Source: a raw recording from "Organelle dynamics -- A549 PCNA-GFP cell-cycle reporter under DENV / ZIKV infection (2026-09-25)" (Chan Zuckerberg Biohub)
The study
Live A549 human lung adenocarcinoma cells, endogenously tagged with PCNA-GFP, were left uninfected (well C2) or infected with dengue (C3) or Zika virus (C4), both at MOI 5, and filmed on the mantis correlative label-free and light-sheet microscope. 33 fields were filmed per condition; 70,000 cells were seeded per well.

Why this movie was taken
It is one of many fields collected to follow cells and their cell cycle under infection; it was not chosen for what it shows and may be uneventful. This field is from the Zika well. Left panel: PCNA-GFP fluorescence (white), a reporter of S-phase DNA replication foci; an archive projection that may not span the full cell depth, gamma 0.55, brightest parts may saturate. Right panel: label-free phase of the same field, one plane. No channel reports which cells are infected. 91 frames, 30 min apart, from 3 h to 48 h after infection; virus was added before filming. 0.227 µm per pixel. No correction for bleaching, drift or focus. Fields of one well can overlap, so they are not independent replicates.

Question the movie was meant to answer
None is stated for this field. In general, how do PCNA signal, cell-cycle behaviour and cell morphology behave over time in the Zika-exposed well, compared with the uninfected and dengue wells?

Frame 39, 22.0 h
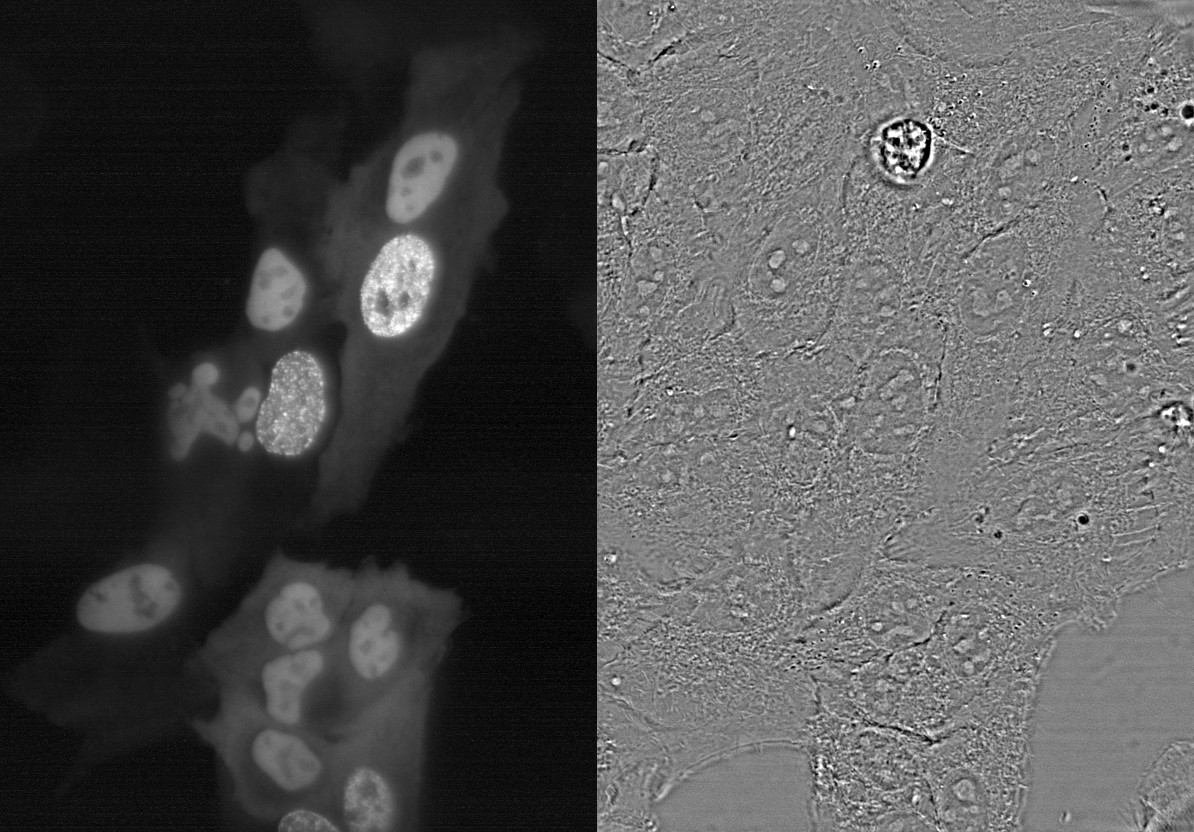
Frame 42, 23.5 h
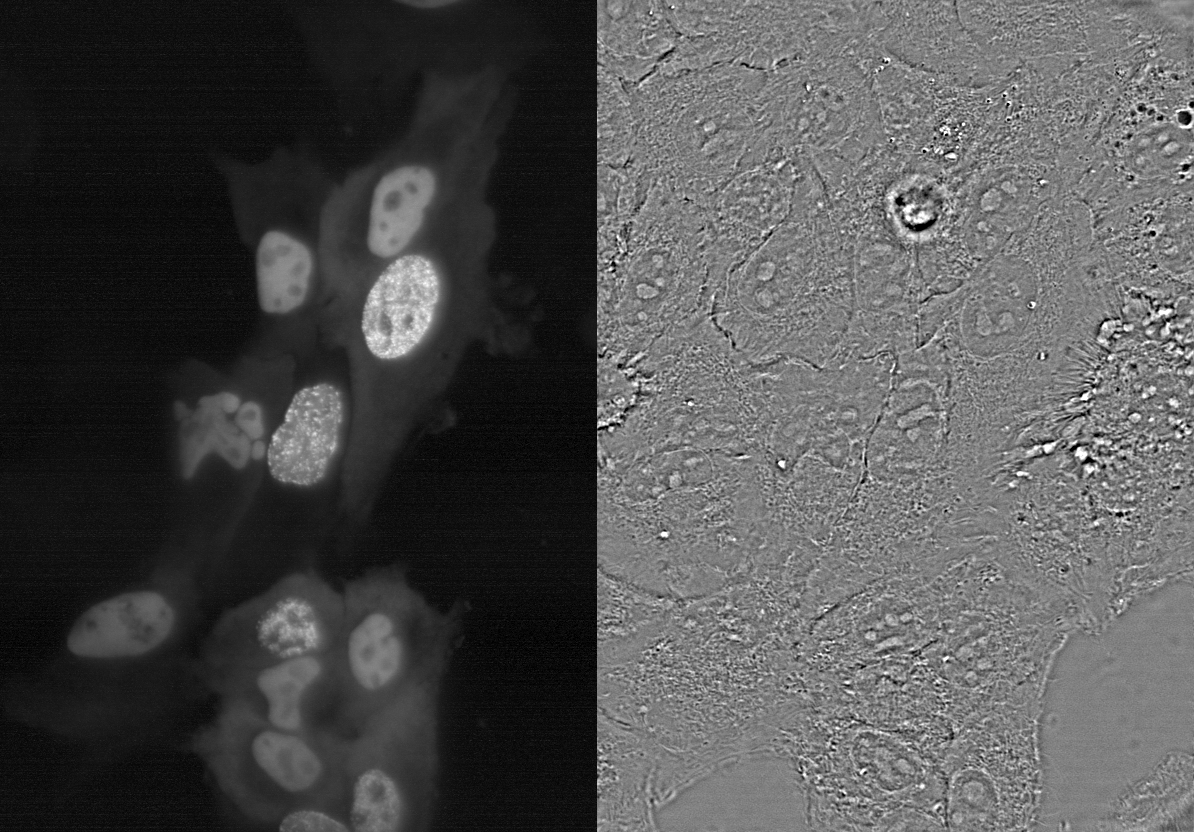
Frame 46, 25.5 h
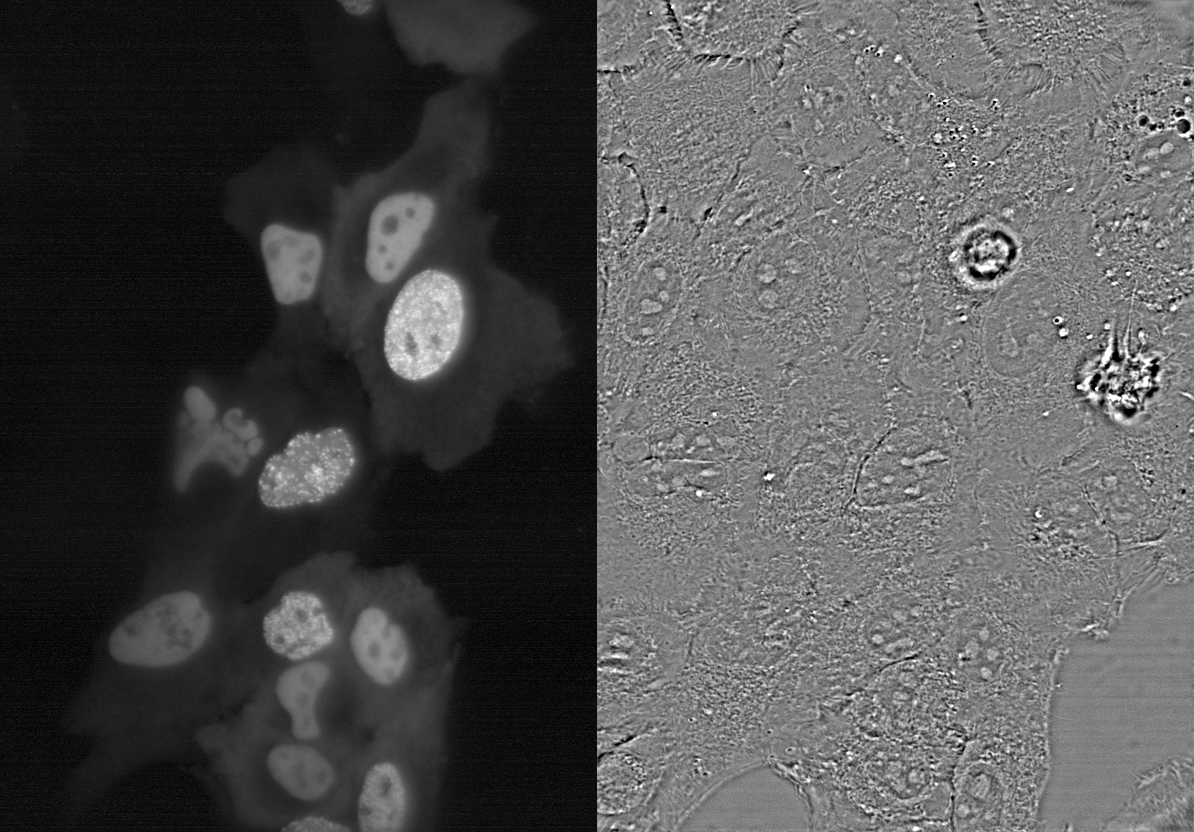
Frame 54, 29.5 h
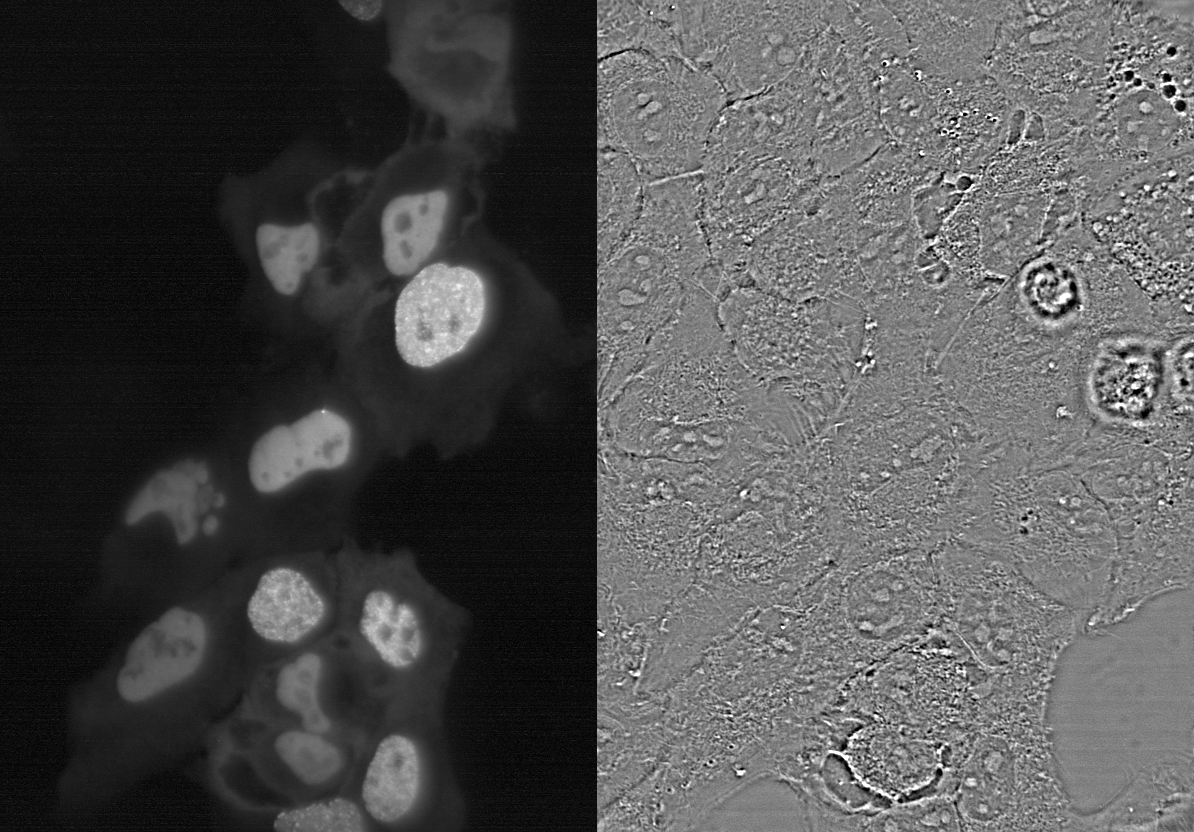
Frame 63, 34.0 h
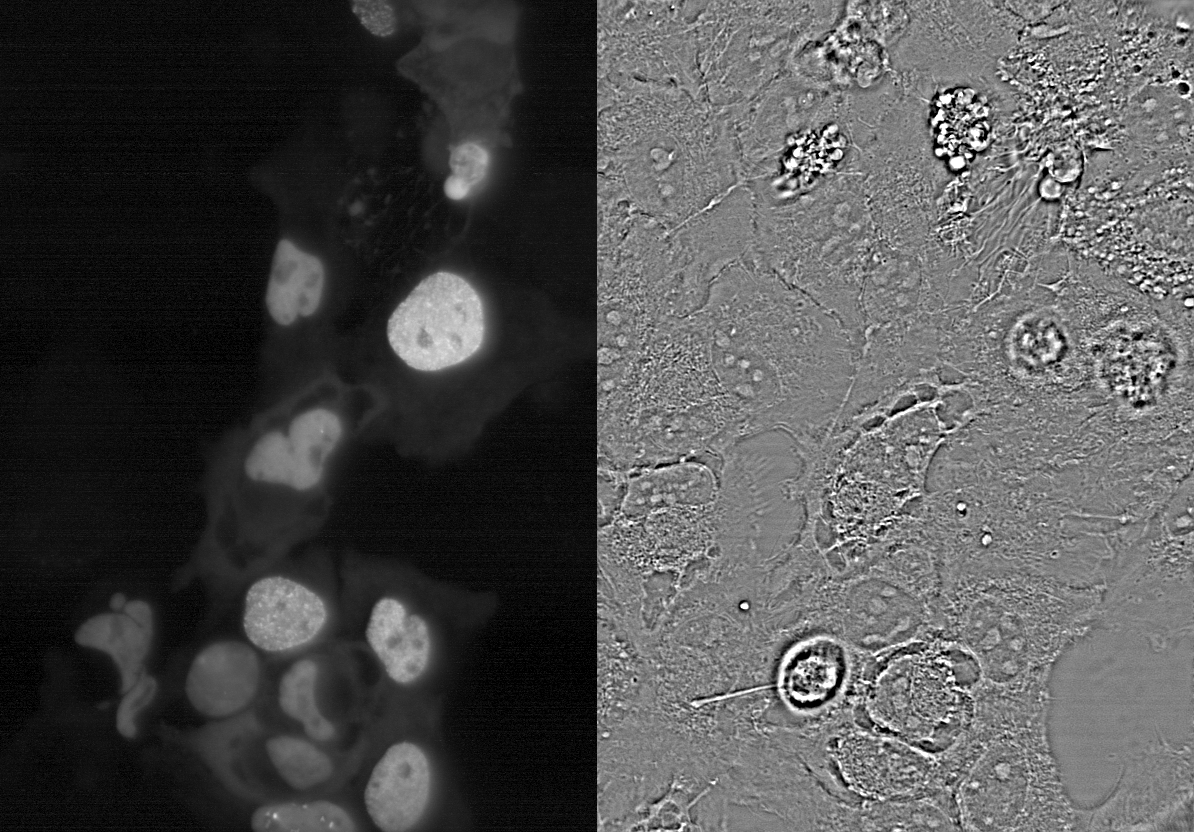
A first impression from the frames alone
Crescent nucleus wrapped around a round, granular, PCNA-poor body: possible cell-in-cell structure. Seen: a PCNA-poor area lies beside this nucleus from about 19.5 h. The nucleus bends into a crescent around it, and PCNA-containing cytoplasm partly encloses it. At 31 to 35 h phase shows a rounded granular body there with crescent-shaped sharp borders; later the nucleus splits into round pieces along its rim (about 40 to 42.5 h). The notes offered organelle-rich cytoplasm or a viral compartment. Established: a host nucleus pushed into a crescent with a crescent-shaped space around an inner body is typical of entosis, and most cells here are dim or untagged, so an engulfed untagged cell would look like a PCNA hole. In other work Zika also builds large perinuclear factories that indent nuclei. Inference: an engulfed or overlapping untagged cell would explain shape, granularity and the crescent clefts together. Against it, no obvious untagged body is released when the group rounds up at 43 to 44 h.

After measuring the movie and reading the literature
Zika-well nucleus bends around a home-grown granular body
In one Zika-exposed lung cell a grainy, round, PCNA-poor body about 13 µm wide built up beside the nucleus as it bent into a crescent, then a ring of clear spaces formed and shrank before the cell died; this fits the known Zika virus factory and vacuoles better than a swallowed cell.

What is not tested comes first: no ER, membrane or viral marker and no z-stack is available here, so what the body is made of is inferred. The structure itself is real; the cell-in-cell reading is not supported.

The crescent cell and its lower neighbour appear to be daughters of a division at 5 h. From about 13 h PCNA dims beside the upper nucleus: 0.80 of its surroundings at 13 h, 0.51 at 19.5 h, 0.40 at 27.5 h. A second method agrees. It then partly refills, to 0.75-0.81 at 40-41 h, which the simple story of a steadily growing factory does not predict. The nucleus bends meanwhile, solidity falling from 0.95 to 0.72 by 40 h. The body is 12-14.5 µm wide, granular by eye though not by our texture measure, and without its own nucleus in the phase plane. No cell is seen to enter. The sister gains a weaker PCNA-poor zone (0.86 to about 0.4), with two readings against it, and its nucleus is not a crescent.

The clefts were the best argument for entosis. They start as separate holes at 27.5-28.5 h, merge around nucleus and body together, and shrink again in both sisters. An entotic vacuole should surround the inner cell and leave the host nucleus outside. Similar rings occur in 6 tagged Zika-well cells: 4 here and 2 in field 0170. Of those, 2 combine a marked body, an indented nucleus and a ring. The upper cell here died at 34 h with its ring open, so shrinking is not general. Field 0398 did not show the sequence. Tagged cells in two uninfected fields and one dengue field did not, though a dengue-well untagged cell was vacuolated and uninfected nuclei can be bent. Scoring was by eye, on sampled frames, from one well each: no rate follows.

Could imaging create it? The projection may miss depth, so an overlying cell could mimic dim PCNA, and the ratios are blurred by light from above and below. But phase, a single separate plane, shows the same body and clefts, and nothing there is spliced or saturated. Phase in one plane could miss a nucleus elsewhere in depth.

The nearest known paper opened reports a juxtanuclear Zika viroplasm with a bean-like nucleus, on this timescale; sizes match another, and Zika vacuolisation is known. Left as new is only the order of events seen through PCNA exclusion, in very few cells.

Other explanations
Entosis or engulfed untagged cell: about 4%. For: crescent nucleus, clefts. Against: no entry seen, no inner nucleus in one plane, clefts enclose the host's own nucleus with the body, 6 cells with rings, no body released. Untested: other planes, membrane.
Untagged cell lying over or under: about 6%. A partial-depth projection could show it as dim PCNA; but the body stays with the nucleus for over 20 h and has no nucleus of its own in phase.
Ordinary organelle-rich centrosome region, Golgi or aggresome, not viral: about 10%. Not excluded by any marker; the uninfected sample is small.
Clefts as gaps between retracting neighbours: about 15%, for the sister pair's clefts only, which lie at cell borders; less plausible in the upper cell and 0170 cells.
Imaging: see full report; projection alone is unlikely because phase, a separate single plane, shows the body and clefts.

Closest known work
Nearest, opened in passages: PMC8699624. ZIKV in SNB19 cells forms a juxtanuclear toroidal or spherical viroplasm and a concave bean-like nucleus; DENV does so more slowly (48 h). Same geometry and timing; differs in cell line and in using ER/viral markers.
PMC10754076 (passages opened): live super-resolution of ER clusters converging into perinuclear main compartments of 50-300 µm2. Same gradual build-up and size; different markers.
PMC7508361 (passages opened): ZIKV-infected myoblasts show paraptosis-like vacuolisation; cites Monel et al. 2017 (not opened) for massive vacuolisation. Same class of vacuoles; different cells.
PMC5915449 and PMC8435300 (abstracts only): ZIKV perinuclear factories in Vero and glioblastoma cells.
A search for entosis with flavivirus or Zika gave nothing relevant.
Left as new: only the order of events in single cells seen through PCNA exclusion.

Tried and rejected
Automatic tracking of the crescent nucleus merged it with neighbours; replaced by hand-seeded outlines.
A basin detector found the target core (37-67 µm2, frames 30-54). Frames with a hit, of 33: 23, 17 and 5 in Zika movies, 0 and 1 in uninfected, 1 in dengue. Its pictures show many hits are nucleoli or gaps between cells and tagged-cell numbers differ, so the counts are not used as evidence.
Phase-texture SD did not separate body from ring. The sister's single-point reading at 27.5 h and its control direction at 21.5-23.5 h went against a sister zone. Entosis was rejected. Searches 18, 33 and 34 did not return Monel et al. or a paper on this dataset; a check returned no Zika paper.

